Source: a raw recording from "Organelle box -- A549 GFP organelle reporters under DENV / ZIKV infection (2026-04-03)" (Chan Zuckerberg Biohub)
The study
Live A549 human lung adenocarcinoma cells, each well carrying one GFP-tagged organelle marker (LAMP1, NCLN, PNPLA2, RPL36, GOLGA2 or MAP1LC3B), were imaged in 3D every 6 h on a spinning-disk confocal, in two uninfected wells, one dengue-virus well and one Zika-virus well per marker. The collection allows organelle markers to be compared across these conditions.

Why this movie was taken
It is one of nine Zika-well fields (well D4) with the RPL36 marker; it was not chosen for what it shows and may be uneventful. Left panel: GFP-tagged RPL36, a marker for ribosomes, as a maximum projection that may not span the full cell depth, shown with gamma 0.7; the brightest parts can saturate. Right panel: label-free phase of the same field, one plane. Scale 0.352 µm per pixel. Only 4 frames, at 0, 6, 12 and 18 h after the first; filming began a few hours after virus was added, exact delay and dose not given. No channel reports which cells are infected. Cells can move, divide or detach unseen between frames. Contrast is fixed; bleaching, drift and focus are uncorrected. Fields of one well may overlap and are not independent replicates.

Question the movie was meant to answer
In a Zika-virus-exposed well, do the distribution or brightness of the RPL36 signal, or the shape and number of the cells, change over 18 h, and if so how, compared with uninfected wells?

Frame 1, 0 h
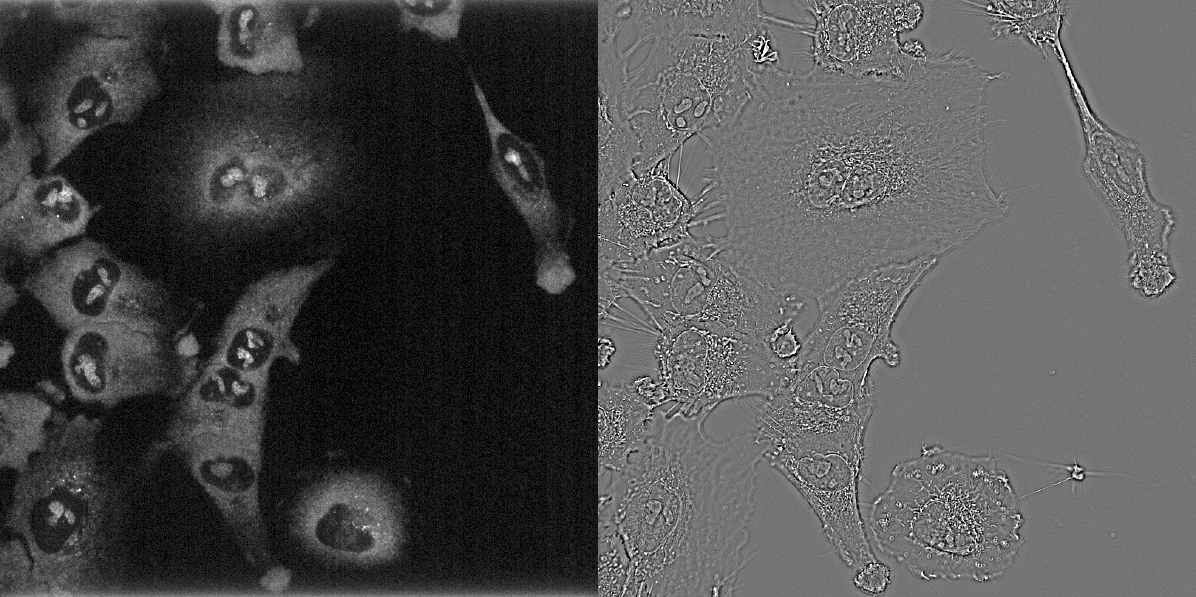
These A549 lung carcinoma cells are making and using ribosomes, and GFP-RPL36, a protein of the large (60S) subunit, marks both ends of that route. RPL36 is known to be made in the cytoplasm, imported into the nucleus and assembled with ribosomal RNA in nucleoli, before pre-60S subunits pass quickly through the nucleoplasm and out to the cytoplasm. The cells show that pattern now: bright, lobed nucleoli, dark nucleoplasm and a diffuse cytoplasmic pool, suggesting that nucleolar organisation is largely intact, though a still frame cannot measure production rate.

Zika's RNA genome is translated by host ribosomes at the ER and, in other work, its capsid protein can enter nucleoli. The experiment therefore asks whether infection redistributes or depletes RPL36, or makes cells round up and detach.

Most cells are spread and attached, with thin protrusions. The cells already vary: a very large, flat cell appears to hold two nuclei, and its RPL36 signal fades toward its thin margin, while the rounded cell near the bottom has much fainter nucleoli, perhaps because of focal depth or its own physiology. I see no clear widespread virus damage, but infection may be early, and nothing identifies infected cells. This is the baseline for change within this field; a virus effect would need the uninfected wells.

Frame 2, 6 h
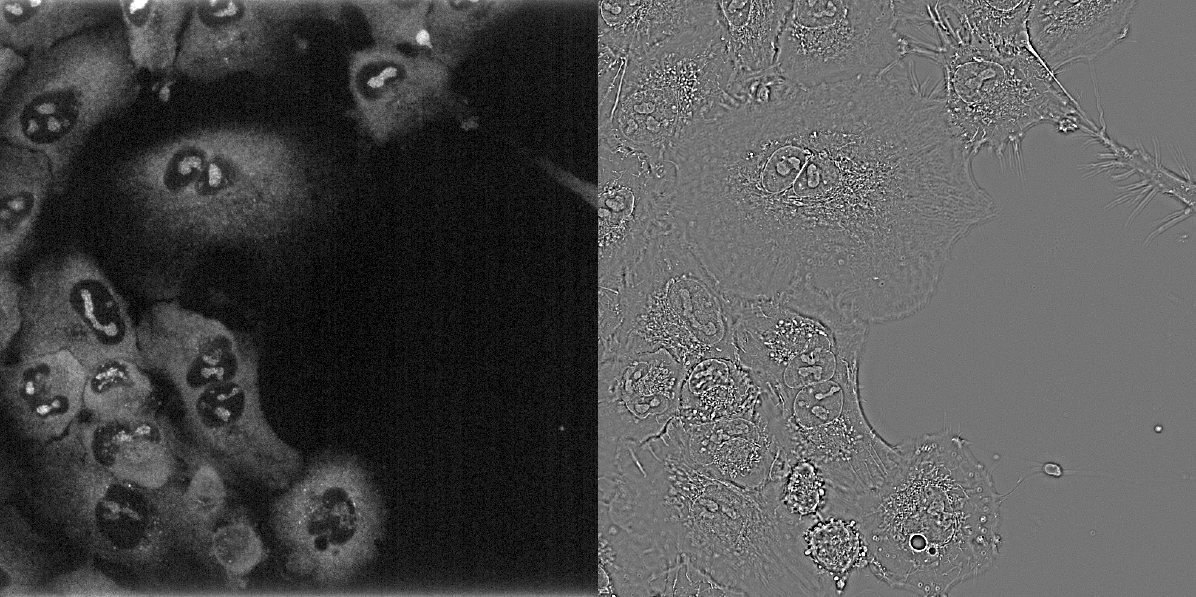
Most cells still keep RPL36 in bright nucleoli and a diffuse cytoplasmic pool, with no field-wide shift in the ribosome signal. In the crowded cluster, though, three neighbouring nuclei are now bent around a granular cytoplasmic mass that still contains RPL36. One is C-shaped with a few compact nucleoli; the other two hold RPL36 in many small pieces, and one of these, in a cell that is rounding, has coarse strands that could be condensing chromatin. Zika gathers ER into compartments beside the nucleus in other work (PMC10754076), and such a mass might indent it, but a cell's own centrosome and Golgi region, or recent division, could do the same. One frame cannot decide.

Below them, two small, rounded, blebbing cells show diffuse RPL36 without clear nucleoli. A short, thin bridge seems to join them, so they are probably sisters just after division, though early death remains possible. The lower, round-outlined cell has gained round vacuole-like bodies beside its nucleus, the largest about 6 µm across; swollen endosomes, virus-linked vacuoles or lipid droplets are all possible. Its nucleoli are now clearer, so their faintness at 0 h may have been partly focal depth.

The large binucleate cell stays spread. Two other nuclei still abut, in one cell or in two tightly joined sisters. Other cells have migrated, making cell counts unreliable.

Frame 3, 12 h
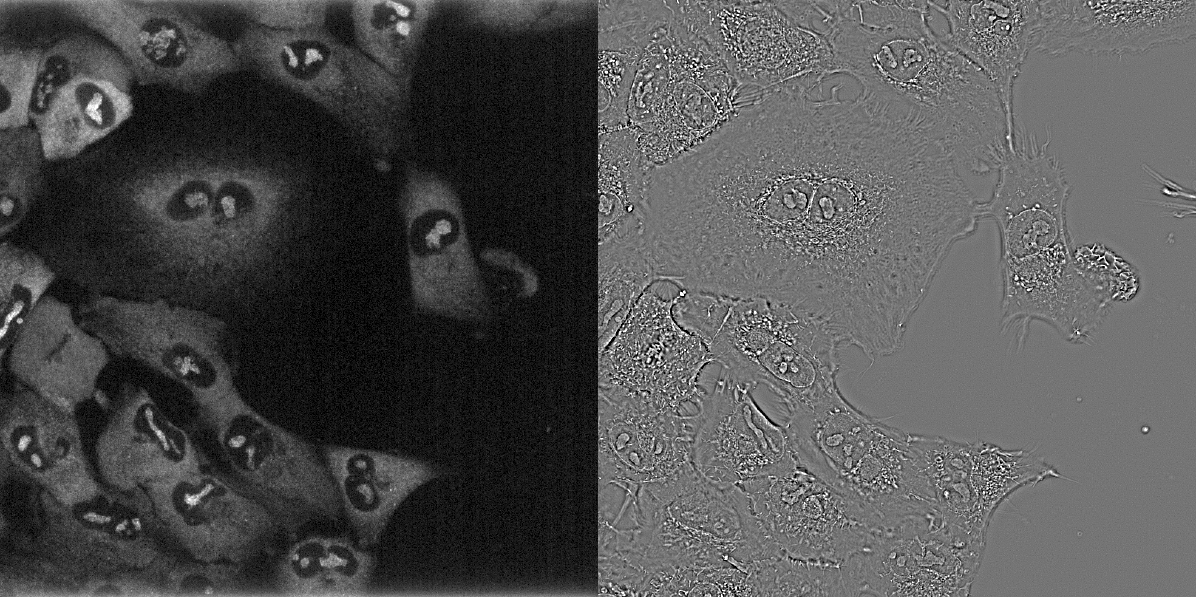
At least one cell in the crowded cluster is dividing, so the cell cycle continues in this virus-exposed field. Its RPL36 is diffuse, with no nucleoli or nuclear boundary, and a narrow dark bar crosses it: almost certainly a metaphase chromosome plate seen edge-on, which excludes ribosomes. Nucleoli are known to disassemble in mitosis as rRNA transcription stops, so this loss of nucleolar signal need not be viral damage.

Around it, most interphase cells keep compact or elongated nucleoli. Bent nuclei persist: just below the metaphase cell, one hooks around a granular mass, with two bright nucleoli and a third, fainter one in its far lobe. It may be the C-shaped nucleus of 6 h, though I cannot trace it. Near the lower edge another nucleus is deeply cleft into two lobes. So the bent shape is not confined to 6 h, but its cause, viral or ordinary, stays open.

The two nuclei that abutted at 6 h, about 15 µm apart between centres, now have likely counterparts about 34 µm apart, each with a rounded granular mass on its outer side, as expected if sister cells are moving apart. The two rounded cells are gone; they may have respread, divided or detached. At the open edge, one cell's margin is thrown into a thick, folded crescent holding dim RPL36, probably a ruffle.

The giant binucleate cell stays spread with intact nucleoli. Brightness differs between neighbours, but I see no field-wide loss of RPL36.

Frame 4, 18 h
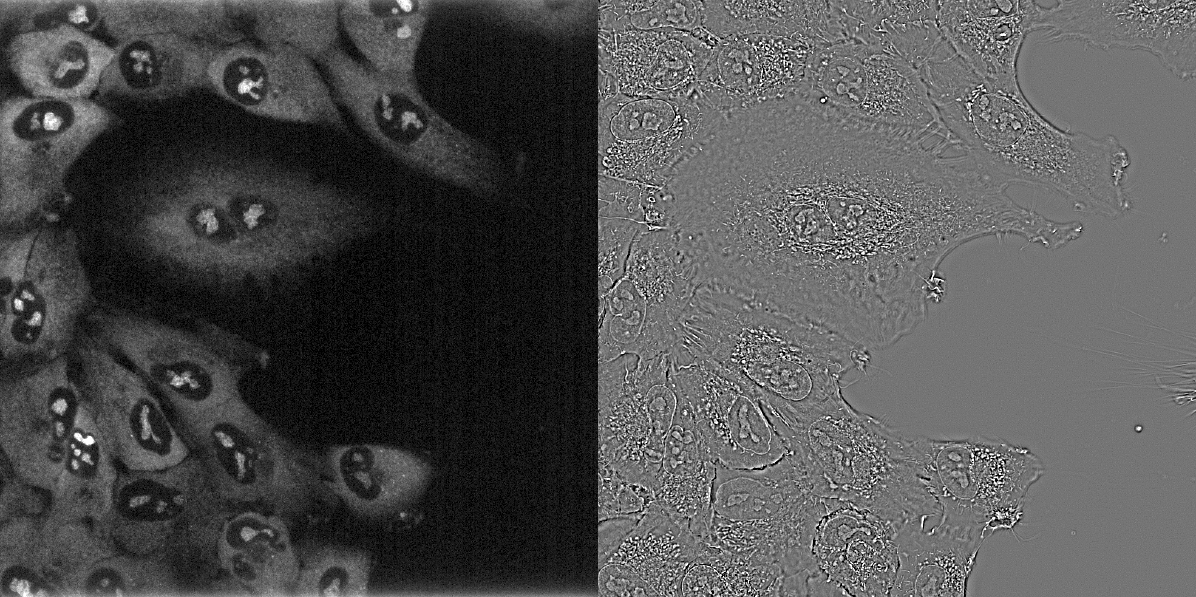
The cells still keep RPL36 in bright, lobed nucleoli and a diffuse cytoplasmic pool at 18 h, with nucleoli typically two to three times as bright as the cytoplasm, so ribosome assembly and export probably continue in most of them. The metaphase cell is gone, and its daughters cannot be identified. Just below its position two nuclei lie close together, but they look unlike sisters: one is bent, with nucleoli in a row and a small fainter lobe, much like the hooked nucleus that already lay there at 12 h. The other holds several compact nucleoli and could be a new G1 nucleus, since these are known to rebuild small nucleoli that later fuse.

The giant cell keeps both nuclei and their nucleoli, and has drawn its spread margin into a long protrusion toward open space, stretching its ribosome-rich centre the same way. Small granular tufts now sit on several free edges, perhaps ruffles or adhering cell debris. Near the bottom, a round-outlined cell has a nucleus curved around a rounded granular mass, poorer in RPL36 than the surrounding cytoplasm. A separate dark body beside it has faint internal RPL36, so it may be a nuclear lobe rather than a vacuole. A viral replication compartment could look like this, but one unmarked cell is weak evidence.

Over 18 h, cells moved and at least one entered mitosis, without field-wide RPL36 loss or obvious mass death. Infection may be sparse, early or mild; only the uninfected wells can separate a subtle effect from normal variation.

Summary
A549 cells build ribosomal subunits in nucleoli and export them to the cytoplasm, and steady-state GFP-RPL36 marks both places. From 0 to 18 h most interphase cells keep this pattern of bright, lobed nucleoli, darker nucleoplasm and a diffuse cytoplasmic pool, so nucleolar organisation is maintained, though synthesis and export rates are not measured. At 6 h, three neighbouring nuclei are bent around granular cytoplasm, two of them with fragmented nucleoli, and two small rounded cells, probably new sisters, lack clear nucleoli. Bent or cleft nuclei are still present at 12 and 18 h. At 12 h, one cell almost certainly is in metaphase: its nucleoli have dispersed and its chromosome plate excludes ribosomes. It is gone at 18 h, and its daughters cannot be identified. Cells also migrate and change shape; the giant binucleate cell extends a long protrusion by 18 h. The population stays largely attached.

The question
This movie answers partly. The cells show no field-wide loss or redistribution of RPL36 and no mass rounding or detachment. Nucleoli stay about two to three times as bright as the cytoplasm (medians 2.3, 2.1, 2.4 and 2.8 over the four frames), within the spread of two fields, one from each uninfected well (2.1 and 2.7 at 0 h, 2.7 and 2.9 at 18 h). Cytoplasmic RPL36 around the nuclei falls by about a quarter, mostly by 6 h; it also falls in those controls, by about a tenth to a fifth, so spreading, bleaching or focus may explain it. Local changes are bent nuclei from 6 h, rounded cells and vacuole-like bodies at 6 h, and mitotic dispersal of nucleoli at 12 h. None is specific to Zika: occasional bent or lobed nuclei, and rounding or dividing cells, also occur in the uninfected fields. Two other fields of this Zika well look more affected, with many nuclei cut into petal-like lobes at 12 to 18 h and bright, rounded, probably dying cells at 18 h; I did not see that extent in three uninfected fields. This field may therefore be mildly or sparsely affected. Cells crossing the field edge make counts unreliable, infected cells are unmarked, and a few fields from single wells cannot establish a virus effect. Absence of a clear effect here cannot establish resistance to infection.

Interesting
1. The giant cell keeps two abutting nuclei, both with nucleoli, in every frame. It may be polyploid after failed cytokinesis; fusion is also possible. I am confident that it is binucleate, but not of its origin. DNA-content staining, and longer lineage imaging in uninfected wells, would test this.

2. Two other nuclei abut at 0 and 6 h, about 15 µm between centres, but two likely counterparts sit over 30 µm apart at 12 and 18 h. They may belong to sister cells separating late; at 12 h a granular mass lies on the outer side of each, in mirror image. Confidence is moderate to low because identities are uncertain; a membrane dye and imaging every 10 minutes would show whether a boundary lay between them.

3. Nuclei bent around granular cytoplasm appear at 6, 12 and 18 h, so this is not just a brief stage seen once. Zika replication compartments are a real candidate: in other work they are perinuclear ER masses of 50 to 300 µm² that rise from about 16 h after infection (PMC10754076), which would fit the later frames better than 6 h. The cell's own centrosome and Golgi region, or abnormal division, remain alternatives, since bent nuclei also occur without virus. Frequent imaging, then staining for viral envelope protein or double-stranded RNA, would separate these.

